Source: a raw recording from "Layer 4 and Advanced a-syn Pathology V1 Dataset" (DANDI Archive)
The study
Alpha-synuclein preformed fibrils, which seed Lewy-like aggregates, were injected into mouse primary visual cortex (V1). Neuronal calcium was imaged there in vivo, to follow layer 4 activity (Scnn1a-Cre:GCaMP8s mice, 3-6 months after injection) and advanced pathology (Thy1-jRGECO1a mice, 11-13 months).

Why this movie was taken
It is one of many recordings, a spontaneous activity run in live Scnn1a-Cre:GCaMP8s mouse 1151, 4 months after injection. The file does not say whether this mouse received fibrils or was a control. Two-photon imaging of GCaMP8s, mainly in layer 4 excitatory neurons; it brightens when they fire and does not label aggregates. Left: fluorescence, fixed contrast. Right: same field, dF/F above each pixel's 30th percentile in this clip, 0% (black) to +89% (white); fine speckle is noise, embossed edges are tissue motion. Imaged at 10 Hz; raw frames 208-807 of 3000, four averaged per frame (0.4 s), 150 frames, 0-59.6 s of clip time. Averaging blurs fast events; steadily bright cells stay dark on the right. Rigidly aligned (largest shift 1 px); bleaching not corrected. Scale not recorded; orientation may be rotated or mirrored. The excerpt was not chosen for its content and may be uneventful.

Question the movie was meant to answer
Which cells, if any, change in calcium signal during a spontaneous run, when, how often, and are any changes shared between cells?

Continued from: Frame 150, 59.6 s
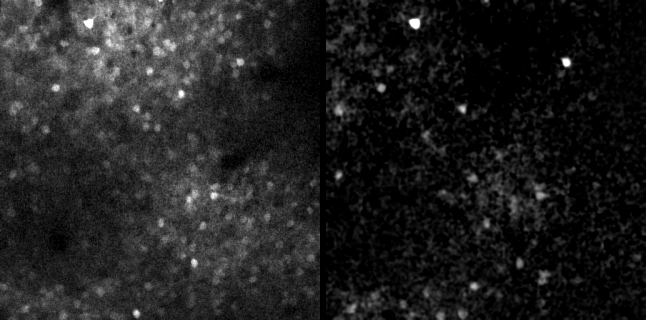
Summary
Layer 4 excitatory neurons receive thalamic input and excite one another. Spikes admit calcium and brighten GCaMP8s, and the signal fades as calcium is cleared. Over this minute activity was sparse and mostly staggered, mixing short bursts with episodes of many seconds. A cell at the edge of the imaged field was high from 0 s, fell to about half by 13.2 s and was near baseline by about 24 s. A neuron flanking the dense patch and its neighbour jumped together at 2.8 s; the flank cell stayed high to about 18 s while the neighbour declined slowly. After a lull near 22 s, a patch-margin soma was strong from about 25 to 31 s, with a dip at 27 s, faded over the next 10 s and fired again at 51 s. Several cells rose between 38 and 40 s, then dispersed one by one. A second flank soma was raised from about 31 s until 59 s, the longest episode, and was still near half its peak at the end. The sparser cluster was briefly recruited near 44.8 s. From 56 s many somata, mostly outside the dense patch, began to rise, and by 59.6 s two, one in the patch and one at its far edge, were at the top of the dF/F scale. Repeated firing probably sustained the long episodes.

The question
The movie answers this partly. It clearly shows which cells change and roughly when: compact somata are raised in different combinations at 0.0, 19.6, 40.0, 46.0 and 59.6 s. Few cells had a single event. The neuron that fired sharply at 14.4 s was also raised before 7 s, near 18-20 s and from about 35 to 51 s, and the sparser cluster's bright soma peaked near 45, 50 and 58 s. Event rates cannot be read, because averaging, saturation and the percentile baseline hide individual and near-continuous firing. Sharing is limited. With local background removed, the 40 s cluster (about 9 onsets in 2 s) is no denser than independent timing can give. Only 56-59 s exceeds chance (17-18 onsets in 2 s among about 100 somata, against 12 or fewer in 99% of shuffled records), and a focus shift may contribute there. No event recruited the whole field. Treatment effects cannot be judged.

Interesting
1. Many neurons stay elevated for about 5-15 s, and one for about 28 s, while their neighbours change independently. Such long episodes were similarly common in another run of this mouse and in runs of two other mice (about 40-55% of the responsive somata held above half their peak for at least 5 s), so they are not peculiar to this clip, although no mouse's treatment is stated. This could reflect sustained spiking or slow calcium clearance; slow focus drift may shape the gradual ramps, but not the jumps within 0.4 s. In other work, fibril-seeded mice had more spontaneous cortical activity but unchanged decay kinetics [PMC8643497], which leans towards firing. Cell-attached recording during imaging would separate the two, and control mice would test for pathology.

2. Adjacent somata at the patch's far edge rose several times as a group (about 33, 39 and 54 s; still raised at 46.0 s). Most of them covary moderately, but the soma that dominated by 59.6 s hardly follows the others. They may share input or connections. Confidence is low, because overlapping signal and motion could link them. Longer recordings with neuropil subtraction and shuffled-time correlations would test this, followed by targeted stimulation of one cell.

3. Diffuse signal rises and falls by region, as around the sparser cluster at 59.6 s. It could be local axonal and dendritic activity linked to arousal, but focus drift is at least as likely: the texture between active cells changes slowly through the clip. A calcium-independent second fluorophore, with running and pupil recordings, would distinguish them.

